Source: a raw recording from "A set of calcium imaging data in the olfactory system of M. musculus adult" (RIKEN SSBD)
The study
In vivo two-photon GCaMP imaging of the adult mouse olfactory system (sensory neuron cell bodies, their axon terminals in glomeruli, and mitral/tufted cell dendrites and cell bodies), comparing activity during nasal airflow and during odors at several dilutions.

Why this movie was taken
It is trial 2 at airflow rate 50 (probably mL/min) in field posterior2, one of a series repeating trials at different rates (50, 200 and 300 are listed). The labelled structures are mitral/tufted cell dendrites in olfactory bulb glomeruli; the GCaMP variant and mouse line are not given. Both panels show the same 509 x 509 µm field. Left: fluorescence (gray, fixed contrast, lightly smoothed). Right: dF/F against the mean of 0-9 s, blurred by 4 µm: black no change, red +30%, yellow +80%, white +150% or more, blue -25%, cyan -50%. There are 104 frames 0.429 s apart, from 0.0 to 44.2 s of a 45 s recording, as a 3-frame running mean. Airflow times were not recorded; onset near 13 s is inferred from other sampled trials, and the end is unknown. Motion and bleaching are uncorrected. Single sniffs cannot be resolved; fast flicker or banding may be aliasing.

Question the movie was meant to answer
Does mitral/tufted dendrite fluorescence change around nasal airflow at this rate and, if so, where, when and in which direction?

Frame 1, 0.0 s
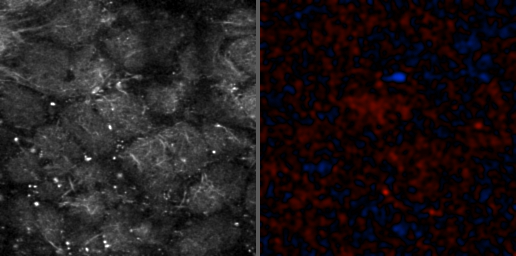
Mitral and tufted cells, the bulb's output neurons, each send a primary dendrite into one glomerulus, where it branches into a tuft. Here the GCaMP-filled tufts pack into rounded, mesh-like territories tens of micrometres across, with coarser dendritic branches visible in several. The darker seams between them probably hold unlabelled periglomerular cells, glia and vessels. The scattered compact bright spots are of uncertain origin, perhaps autofluorescent granules or indicator aggregates.

In each glomerulus, axons of sensory neurons sharing one odorant receptor release glutamate onto the tufts. Calcium then enters through NMDA receptors and voltage-gated channels, and GCaMP brightens. Local interneurons can suppress both the sensory terminals and the tufts. From other work, many sensory neurons also respond to air pressure, to a degree that depends on their receptor (PMC8007577, PMC13116878), so airflow without added odor might excite some glomeruli and, through inhibition, quiet others. This trial tests that at the 50 setting.

The tufts are now in their baseline state, before the inferred airflow onset. Most glomeruli sit close to their own 0–9 s mean, with a fine mix of small rises and dips that is mostly noise. One of the middle pair of glomeruli, the one beneath the thin process and beside the large central glomerulus, is about 5% above its mean, possibly from spontaneous or breathing-linked activity. The small isolated dips and hot spots could equally be tissue movement. No glomerulus is strongly active.

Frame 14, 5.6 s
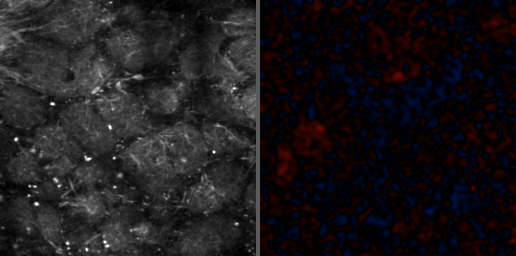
The tufts remain in their baseline state, with weak activity that comes and goes in individual glomeruli. The middle-pair glomerulus that was slightly raised at the start is back near its mean within a second. Small rises of about 4–8% then appear in other territories at different times: a small round glomerulus right of centre and one near the lower right corner at about 3.9 s, the right edge at 4.7 s, and two neighbours at left by 5.6 s. Each fills much of a glomerulus, as expected if sister dendrites share input, so some probably reflect spontaneous or breathing-driven activity, though they barely exceed the flicker. The weak field-wide dip and recovery could be movement or aliased breathing.

One change lasts longer. The thin process with a swelling, between the upper glomeruli, stays about 15–20% below its mean until about 2.6 s, then brightens past it by 5.6 s. It may be a dendrite or juxtaglomerular cell gaining calcium, but more of its length is now visible, so drift into focus is just as plausible.

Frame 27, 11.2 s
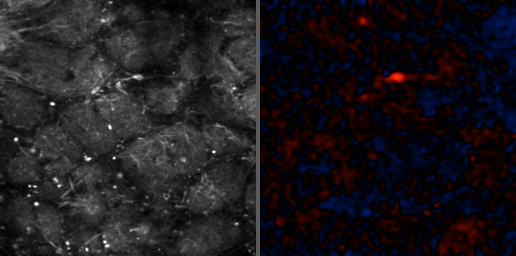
The tufts are still in their baseline state before the inferred airflow, and activity keeps flickering through separate glomeruli without recruiting the whole field. The two left neighbours fade within a second, a small glomerulus below them rises at 7.3 s, and several lower-left territories brighten together at 9.4 s and weaken by 10.3 s. The lower-right glomerulus is now raised again, as at 3.9 s. Its rise fills the territory, which fits shared, perhaps breathing-driven input to sister tufts. Dips are equally brief, as in the glomerulus below the thin process at 6.4–7.3 s, so they are weak evidence for inhibition.

The process with the swelling behaves differently: it brightens steadily to a little over 30% above its mean, and the rise extends along its neurites on both sides. Sustained calcium entry into one cell could do this, but a nearly monotonic climb over many seconds, without decay, favours slow drift into focus. Because it began before the inferred onset, it should not be counted as an airflow response.

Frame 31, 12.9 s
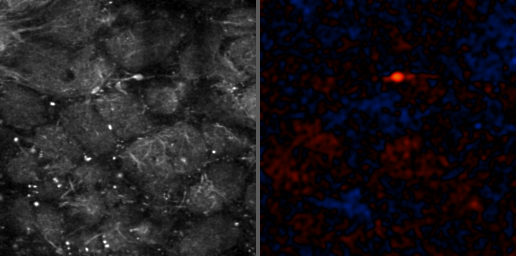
Tufts are still in their baseline state close to the inferred airflow onset, with no clear response yet. The large central glomerulus and several small glomeruli at left edge up to only about 2–5% above their means by 12.9 s, no larger than earlier baseline flickers. The rises spread across territories, so weak shared or breathing-linked input is possible. In the other trials at this rate the same glomeruli do not rise at this moment, so this is better read as another spontaneous episode than as the first airflow-driven input.

Meanwhile the lower-right glomerulus returns near its mean by 12.0 s, showing that its rise was transient. The lower-left glomerulus with coarse dendrites is about 7% low, while the one below the thin process dips by about 4% from 12 s. Interneuron inhibition is possible, but the first dip precedes the inferred onset, and both lie within the range of ordinary fluctuation or focus drift.

The swelling stays bright, about 35% above its mean, without any matching change in the glomeruli around it.

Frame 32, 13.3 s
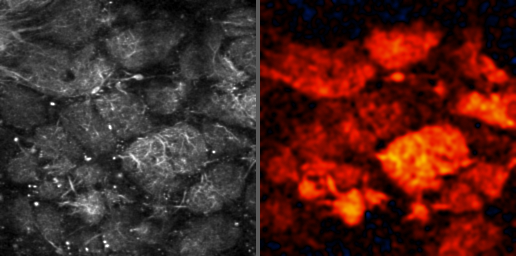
Tufts in many glomeruli now take up calcium almost together, the first strong, widespread activation and a likely response to airflow starting. Within one frame step the large central glomerulus, the one at the right edge and the lower-left one with coarse dendrites climb to roughly 40–50% above their means, and branches in the central tuft stand out. The upper glomerulus rises by about 30%, and the lower-right, left and middle territories by about 15–25%. Dark seams stay near baseline, so this is not a whole-field brightness change. The other trials at this rate start their surge at the same moment in nearly the same pattern, which ties it to the stimulus schedule rather than to a chance sniff.

Abrupt, glomerulus-filling rises fit sensory axons releasing glutamate onto sister tufts, probably amplified by external tufted cells. The uneven strength may reflect receptor-specific airflow sensitivity, though trace odor in the air could contribute. The running mean dilutes the first peak and blurs its onset.

The lower-left glomerulus was dim a frame ago, so that dip was not lasting suppression. The swelling hardly joins the surge, supporting its separate, pre-onset origin.

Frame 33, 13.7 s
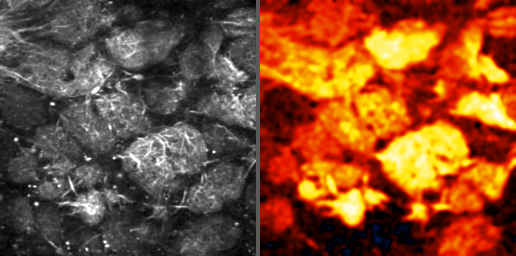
Sister tufts are still gaining calcium, and the activation now includes most glomeruli. The central, upper, right-edge and coarse-dendrite lower-left glomeruli reach roughly 90–120% above their means. The large upper-left glomerulus and the pair beneath it, weak a frame ago, climb to about 60%. Continued glutamate release, indicator rise time and the running mean could all stretch the climb, so these later rises need not mean slower recruitment.

Responses remain selective. The left-edge glomerulus rises only about 10% beside strongly active neighbours, suggesting that its receptor type gets little drive or that its tufts are inhibited; some of even that rise may be out-of-focus light. A dim strip at the bottom stays near its mean. The seams now rise modestly, probably from fine neurites plus out-of-focus light from active tufts.

The glomerulus below the thin process brightens strongly, so its earlier dip was not lasting inhibition. The swelling gains only about 10 percentage points over these two steps, and out-of-focus light from the glomeruli around it could supply that.

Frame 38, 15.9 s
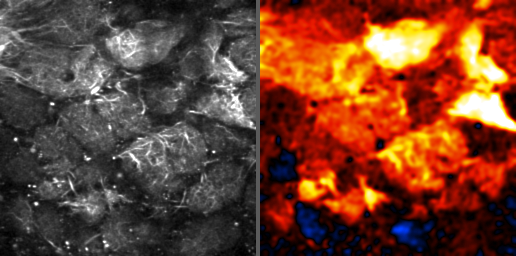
Calcium in the tufts peaks at about 14.2–14.6 s and then falls at different rates, so the glomeruli share an onset but not a time course. The large central glomerulus drops from about 140% to roughly 50% above its mean by 15.9 s, with its coarse branches staying brightest, and the middle pair and lower-right territories fade too. The upper and right-edge glomeruli remain near 135–160%, although the capped scale hides a decline from a higher peak. Airflow has probably not ended: at the 200 and 300 settings in this field, excitation lasts about ten seconds after the same onset. Sensory adaptation or presynaptic inhibition of the axons therefore fits this decay better.

Other tufts now lose calcium. A compact bottom-centre territory falls about 15% below its mean (its core about 25%) and one at lower left about 8%, both from 14.2–14.6 s. A small left glomerulus that first rose weakly slips just below its mean by 15.9 s. The same territories dip in the other trials at this rate, so suppression fits better than chance focus drift. Interneuron inhibition is one route, but other work found that suppressed mitral/tufted calcium is nearly always matched by less glutamate arriving (PMC8059884), so reduced resting sensory release is as likely.

The swelling drops from about 50% at 14.2 s to about 10% as a slight sideways tissue shift begins, so this loss is probably movement.

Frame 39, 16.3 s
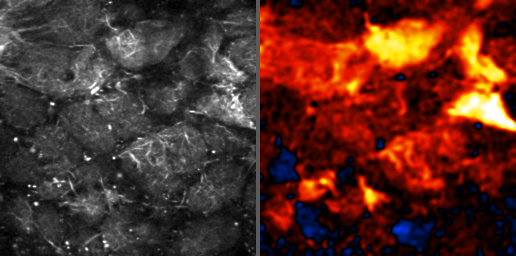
Most tufts now lose calcium together, quickly enough to suggest that their shared excitatory drive has dropped. Within one frame step the middle pair falls from about 40% to 15–20% above its mean and the central glomerulus loses half its rise. The upper-left territories fade, and the upper glomerulus drops from near the capped range to roughly 65–85%. The other trials at this rate fall just as steeply at about this time, so a chance breathing phase is unlikely; adaptation to continuing airflow or presynaptic inhibition of the axons fits better, with calcium extrusion and indicator unbinding setting the decay. The right-edge glomerulus falls more slowly, to about 120–130%, so some of its input probably persists.

In the central tuft, coarse branches outlast the fine mesh, perhaps because thick dendrites clear calcium more slowly. A compact structure with tapering processes at lower left also stays near 70% as its surroundings fade; it may be a juxtaglomerular cell or a dendritic branch point.

The dips at lower left and bottom centre persist without deepening, while the left one grows to about 6%, so suppression is outlasting peak excitation.

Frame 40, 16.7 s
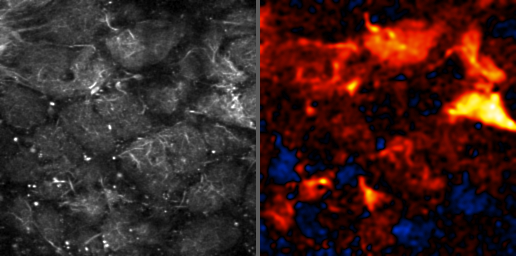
Tufts across the field keep losing calcium at the same fast pace, as expected if excitatory input has largely stopped and clearance now dominates. In one more frame step the upper glomerulus halves to about 30–40% above its mean, and the middle pair comes within 10% of baseline. The central mesh nearly does too, leaving a weak rise mainly along its coarse branches. The right-edge glomerulus drops faster than before, to roughly 90%, so its prolonged input is probably weakening as well.

Suppression now looks broader. The round glomerulus below and to the right of the central one goes from near baseline to about 6% below its mean, and a small dip left of the central glomerulus expands to fill more of its territory. Both dip at this stage in the other trials at this rate, so they are part of the response rather than a chance focus shift. Interneuron inhibition outlasting the excitation, or reduced ongoing sensory input, could produce them. The left and bottom-centre dips persist, while the lower-left one weakens slightly.

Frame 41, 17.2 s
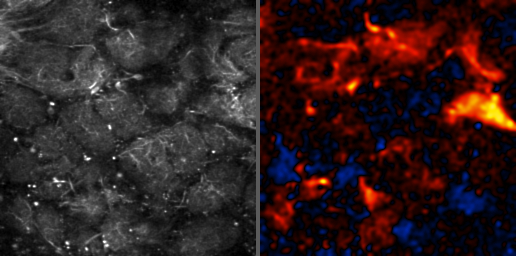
Some tufts that were strongly excited a few seconds ago now start to fall below their own means, so the system is moving from calcium clearance into a shallow undershoot. One of the middle pair, close to baseline a frame ago, becomes patchily lower, and the small glomerulus below the thin process dips by about 4%. Interneuron inhibition outlasting the excitation, or adapted sensory axons releasing less glutamate than at rest, could produce this. The dips are weak and only one frame old, so a slight focus change could still add to them.

The upper glomerulus halves again, to about 20% above its mean. Such successive halving fits near-exponential calcium clearance and indicator unbinding with little new input. Its thin processes outlast the diffuse mesh, though a focus change could also make them stand out. The right-edge glomerulus declines more slowly, to roughly 55%, so some drive probably persists there.

The older left, lower-right and bottom-centre dips hold near 8–10%, while the small lower-left glomerulus is already back at its mean, suggesting that suppression does not end everywhere together.

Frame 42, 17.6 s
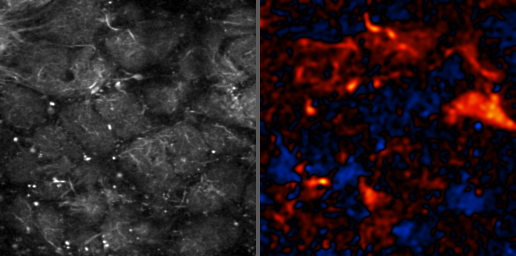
Sister tufts in the right-edge glomerulus keep losing calcium quickly, so the most persistent excitatory drive is probably ending too. Their rise drops from roughly 55% to about 35% above the mean across the whole territory, which fits weaker shared input better than a change in one cell. The upper glomerulus is down to about 14%, and its decline is slowing as it nears baseline. Its thin processes stay brighter than the mesh, through slower clearance or a slight focus change.

The shallow undershoot persists in one of the middle pair and becomes more continuous, and part of the small glomerulus between the upper and right-edge ones also dips. Interneuron inhibition or reduced sensory release could explain this. The running mean makes adjacent frames share data, so persistence alone is weak evidence, but the other trials at this rate show the same shallow pattern. The older left, lower-right and bottom-centre dips hold with little change, and the compact lower-left structure stays about 30% raised.

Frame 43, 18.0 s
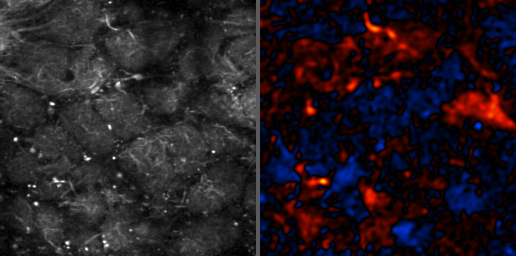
Tufts in the right-edge glomerulus keep losing calcium, falling from about 35% to 23% above their means, with the loss shared across the territory. The thick band-like process above it fades faster, to about 5%, so the two no longer share the same drive. Each step now removes about a third of the right-edge rise, slower than the earlier halving in the upper glomerulus, so a little input may remain here.

The central glomerulus's last branch signal has almost gone, and its upper part joins the shallow undershoot that now runs nearly continuously from the middle pair. A dip crossing glomerular borders fits widespread inhibition or a general fall in sensory release. The other trials at this rate show it too, which argues against random drift or bleaching, although a slight tissue shift that began with the surge may contribute.

The thin process in the upper glomerulus stands out while the mesh around it decays. It appears at this stage in the other trials as well, so either this tissue shift brings it into focus or it has slower activity of its own. The left, lower-right and bottom-centre dips persist.

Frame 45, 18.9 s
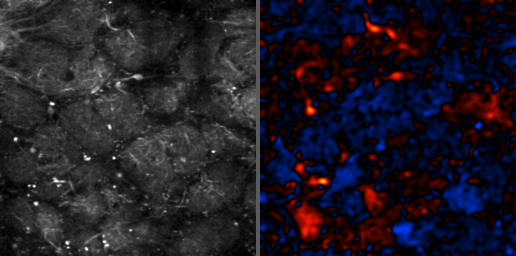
Tufts in one lower-left glomerulus gain calcium while most others are still clearing it, so the field is not simply relaxing to rest. After its dip it has climbed for about two seconds, over the last two frame steps from about 13% to 23% above the mean, and it fills the compact territory, as shared input to sister tufts would. The same glomerulus dips and then rises on this schedule in the other three trials at this rate, so it is a stimulus-locked delayed response, not spontaneous activity. At the 200 and 300 settings, where the neighbours stay excited, it stays below its mean at this time; this fits release from inhibition as the surge wanes, although a rate-dependent sensory input could do the same.

The right-edge glomerulus falls to roughly 10%, leaving its coarse branches brightest, and the band-like process above it has reached baseline sooner. The upper mesh is nearly at baseline, yet its thin processes still stand out.

The shallow undershoot spreads through the central glomerulus and its left neighbours, which suits lingering inhibition or reduced sensory release. Meanwhile the left-side dip holds or eases slightly as the lower-right one deepens to about 12%, so a single uniform cause is unlikely.

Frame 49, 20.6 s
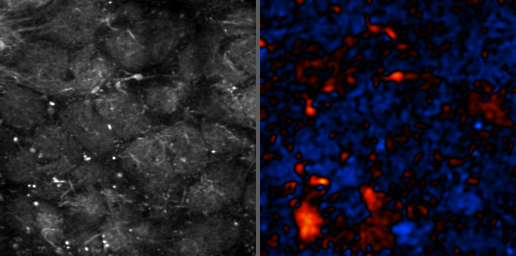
Most tufts have finished clearing the calcium from the main response, but the lower-left glomerulus stays active on its own. Its rise reaches about 32% above the mean by 19.7 s and then nearly levels through 20.6 s, filling the territory. This outlasts a brief baseline flicker and suits sustained shared input or release from inhibition, although the running mean smooths any breathing rhythm. The right-edge glomerulus fades to roughly 5–10% and shrinks to a core, so little drive probably remains there.

The negative signals now separate into two kinds. The compact dips persist at lower right, where the dip weakens slightly to about 10%, just left of the central glomerulus, near 10%, and at bottom centre, near 16–18%. Their fixed territories, shared with the other trials at this rate, fit continuing suppression while airflow probably goes on. Meanwhile a very shallow decrease spreads through the upper right across glomerular borders, which could be slight tissue movement as well as weaker circuit activity.

The swelling has regained its brightness after dropping to its mean near 16.5 s, and its far neurite reappears as tuft activity wanes, again supporting a focus change.

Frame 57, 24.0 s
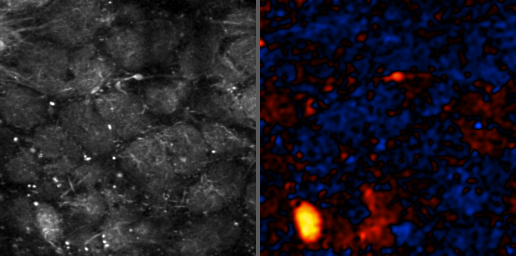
Sister tufts in the lower-left glomerulus go from sustained activity to a second, stronger calcium rise, while most of the field stays near or slightly below its mean. The territory holds at about 35–40% above its mean until 22.7 s, then climbs to about 58% by 23.6 s and 75% at 24.0 s. This step fills the glomerulus and stops at its border, so new shared excitation or local release from inhibition fits better than one active cell or drift. The other trials at this rate make the same step within a frame of this time, and at the 200 and 300 settings this is when the excited glomeruli lose their calcium. Airflow therefore probably ends at about 23.5 s, and this is best read as an off response, though no valve time was recorded.

The adjoining bottom territory stays weakly raised and spreads toward it. The left-edge glomerulus, only weakly raised in the main surge, and a region below the right-edge one rise faintly from 23.6 s. The dip just left of the central glomerulus nearly disappears, but the lower-right and bottom-centre dips persist.

The thin processes of the upper glomerulus and the compact lower-left structure have faded, too slowly for the clearance seen in ordinary tufts; they outlast the surge in the other trials too, so a stimulus-locked tissue shift or separate slow activity could explain them.

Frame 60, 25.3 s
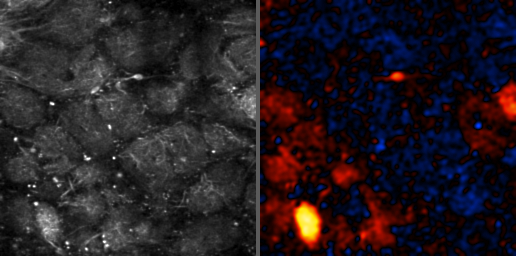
A second, selective wave of calcium entry now recruits tufts beyond the lower-left glomerulus. That glomerulus peaks at about 95% over its mean at 24.9 s, with a brighter core, and has just begun to fall. Several left-side glomeruli rise from about 24.5 s and reach roughly 7–17% by 25.3 s, joined by a small one between them and the central glomerulus. A right-edge territory climbs from 24.0 s to about 25%, and more in its core. The left-edge glomerulus strengthens to about 11%.

Near-synchronous rises in separated glomeruli suggest a common trigger. The other trials at this rate show the same glomeruli rising at the same time, just after the moment when tufts excited at the higher settings fall silent, so the end of airflow is the likeliest trigger. Participation differs from the first surge: the central and upper tufts stay near or slightly below their means, while territories suppressed or weakly driven then now lead. Rebound after suppression, release from inhibition, or receptor types that respond to falling pressure could explain this.

The bottom-centre dip largely fades, consistent with lifting suppression, although the lower-right dip persists at about 7%.

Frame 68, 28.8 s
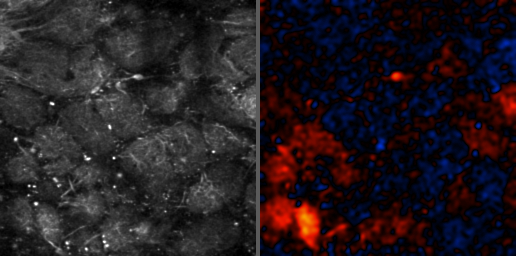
Sister tufts in the lower-left glomerulus now lose calcium, but slowly. Their rise goes from about 80% above the mean at 25.7 s to roughly 45% by 28.8 s, whereas the main response halved within one or two frame steps. Clearance alone can be much faster, so excitatory input is probably waning gradually.

The second wave does not end everywhere together. The small glomerulus toward the central one peaks at about 25.7 s, and the left-edge one weakens after 27.5 s, while the two broader left territories hold near 10–15%. The right-edge territory fades gradually, while the glomerulus in the lower-left corner climbs to roughly 20–25%. Separate inputs, or differing local inhibition, would explain this staggering better than a shared brightness change.

A compact territory between the lower-left and bottom-centre activity dips most clearly at 26.6–27.5 s, then partly recovers. Lateral inhibition from active neighbours is possible, though the dip is no deeper than the one there before the surge. The lower-right dip is gone by 27 s and the bottom-centre territory, suppressed during the surge, rises to about 10% above its mean. Suppression has therefore lifted in both, and in the second it turns into a small rebound.

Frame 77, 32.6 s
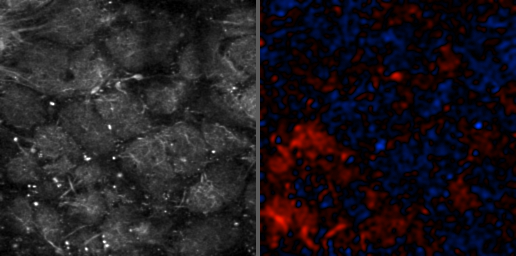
Tufts of the lower-left glomerulus are ending the second wave, losing calcium gradually rather than in one drop. Their rise falls from roughly 45% above the mean at 28.8 s to about 25% by 30.9 s and 12% by 32.6 s, still much slower than clearance after the main surge, so shared input is probably still waning. The lower-left corner glomerulus holds near 16–20% through most of this and now matches it, while the right-edge territory is nearly at baseline by 31.3 s.

The upper of the left territories instead strengthens slightly by 30.0 s, to about 15%, and holds until about 31.8 s before easing. This renewed activity suits a longer or recurring input to that glomerulus rather than one shared decay. The other trials at this rate keep activity in the same left territories at this time, so it belongs to the slow response after the second wave rather than to chance fluctuation. Any dip between the left and lower-left activity is too shallow here to separate from ordinary flicker.

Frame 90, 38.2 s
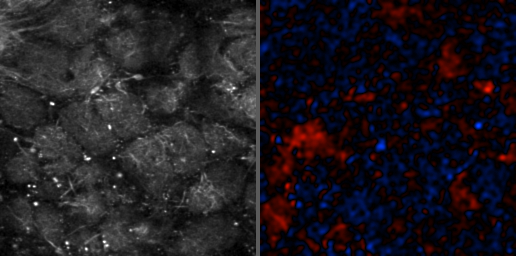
Tufts are settling toward baseline, but a few glomeruli still gain and lose calcium on their own schedules. The lower-left glomerulus finishes its second wave, returning near its mean by about 34–35 s, and the adjoining bottom activity mostly fades. The upper of the left territories instead weakens until 35.2 s and recovers to about 12% by 38.2 s, while the lower-left corner glomerulus stays just under 10% raised.

The round glomerulus below and to the right of the central one brightens across its territory, peaks near 16% at 37.3 s and falls to about 7%. It had dipped after the main surge, so a late rebound is possible, and weak late rises there in two of the other three trials at this rate support that; its modest size also fits spontaneous or breathing-linked input. The small glomerulus between the upper and right-edge ones, also dim earlier, stays 6–9% raised from 34.3 s.

The shallow upper-right decrease largely lifts by 36.5 s, so bleaching alone cannot explain it. The swelling returns to its mean and its far neurite disappears while the process below it brightens. The swelling's slow rise and fall does not recur in the other trials at this rate, again favouring focus drift.

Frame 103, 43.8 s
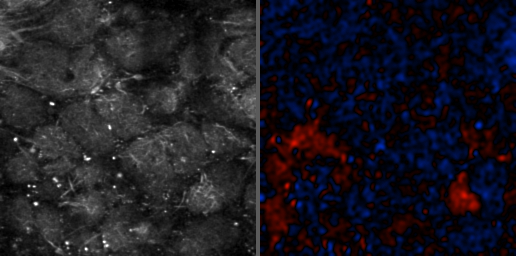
Tufts stay near baseline overall, with a few glomeruli still weakly active long after the main surge. The round glomerulus below and to the right of the central one gains calcium again: it rises from about 7% above its mean at 39.1 s to roughly 13% by 41.2 s, then holds with small fluctuations to 43.8 s. The rise fills the territory, as shared input to sister tufts would. Coming so soon after its 37.3 s peak, and at a size that varies between the trials at this rate, it suggests recurring spontaneous or breathing-linked drive on top of any slow rebound.

The upper left territory remains about 10–15% raised and the lower-left corner glomerulus 5–8%, while the small glomerulus between the upper and right-edge ones holds until about 42.9 s and then fades. These late signals are not synchronized, so they mark slow recovery or ongoing drive rather than a new event.

A shallow decrease returns across the upper field by 43.8 s, crossing glomerular borders. Its disappearance and return favour movement or focus change over bleaching or steady inhibition.

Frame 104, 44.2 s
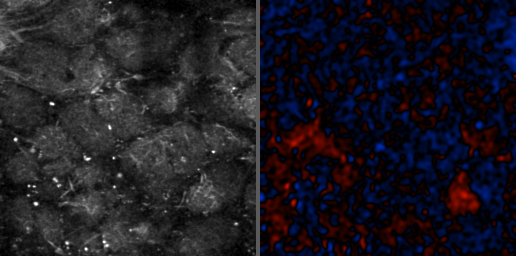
Tufts end the recording near baseline, with no new event in this last step. The round glomerulus below and to the right of the central one stays about 12% above its mean, so its weak input persists. The upper left territory holds at roughly 8%, while the left-edge and lower-left corner glomeruli are within the usual flicker. Compact bright spots carry paired rises and dips on opposite sides, which indicates a sideways tissue shift of about a micrometre since baseline rather than calcium signals.

Across the trial, calcium rose in most glomeruli from about 13.3 s, peaked near 14.5 s and largely cleared within several seconds, while a few territories dipped. A smaller, selective second wave followed at about 23–33 s. The synchronous surge fits airflow-driven sensory input shaped by adaptation and local inhibition. Both waves and the compact dips recur in the other trials at this rate. The second wave begins when excitation at higher rates ends, so it is probably an off response; without recorded airflow times this stays an inference. Only the faint decreases that cross glomerular borders late in the trial remain open to drift.

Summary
Mitral and tufted cells send dendritic tufts into glomeruli, where sensory axons excite them and interneurons can inhibit them. GCaMP reports the resulting tuft calcium.

Until 12.9 s, glomeruli flickered weakly and separately, by a few percent. A near-synchronous surge began at 13.3 s and peaked at about 14.2–14.6 s. The large central, upper and right-edge glomeruli reached roughly 140–200% above their means. Most tufts cleared this calcium by about 18 s, while the right-edge glomerulus lasted until roughly 20 s. Compact bottom, left and lower-right territories dipped by about 8–18%, most of them outlasting the surge.

A smaller, selective second wave followed. One lower-left glomerulus rose from about 17 s to a plateau near 35%, stepped up from 23.2 s to about 95% at 24.9 s, and neared baseline by 34–35 s. Several left glomeruli (about 10–20%) and a right-edge territory (about 30%) joined from 24–25 s, while the dips lifted. The field ended near baseline with a few territories about 10% raised.

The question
The movie answers this largely yes. Dendrite fluorescence changes in both directions. A strong increase in most glomeruli starts near the inferred onset (13.3–14.6 s; see 13.7 s); it fills territories and leaves some neighbours almost unchanged, so a uniform brightness artefact cannot explain it. Decreases are local and weaker (15.9 and 18.9 s). A selective second increase comes at 23–26 s (25.3 s).

The other three trials at this rate show the same surge, compact dips and second wave at the same times and places, whereas the baseline flickers do not repeat. The events are therefore locked to the stimulus schedule, and chance drift or breathing cannot explain them. In the single trials checked at 200 and 300, central and upper tufts stayed excited until about 23.5 s and then fell silent together, so airflow probably lasted about 10 s. If so, the decay here happened during airflow, and the second wave is an off response. Airflow times, breathing and a no-airflow control are still missing, so the cause is strongly supported rather than proven, and trace odor in the air cannot be excluded. Only the faint decreases crossing glomerular borders late in the trial may be movement.

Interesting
1. The two waves used partly complementary glomeruli. The compact lower-left glomerulus that dominates at 25.3 s dipped in the surge, rose as its neighbours decayed, and jumped at the presumed airflow end. At 200 and 300, where neighbours stay excited, it stayed below its mean until the same moment. Release from inhibition fits, but other work found mitral/tufted suppression nearly always matched by reduced glutamate input (PMC8059884), so its sensory axons may themselves be quieted by flow. The pattern is certain; the mechanism is not. Imaging terminals and dendrites together, with and without local GABA-receptor block, would test this.

2. At 50 most tufts decayed within about three seconds while flow probably continued, yet at 200 and 300 part of the response was sustained. Sensory adaptation, or presynaptic inhibition that stronger drive overcomes, could explain this. Confidence in the difference is good, though it rests on one trial at each higher rate. Terminal imaging with timed flow would separate these.

3. Right-edge tufts stayed active longer than central ones, and did so in every trial at this rate, perhaps through prolonged sensory release or weaker presynaptic inhibition. The slower decay is certain, its cause is not. Simultaneous imaging of terminals and dendrites, with and without GABA-B block, would separate these.

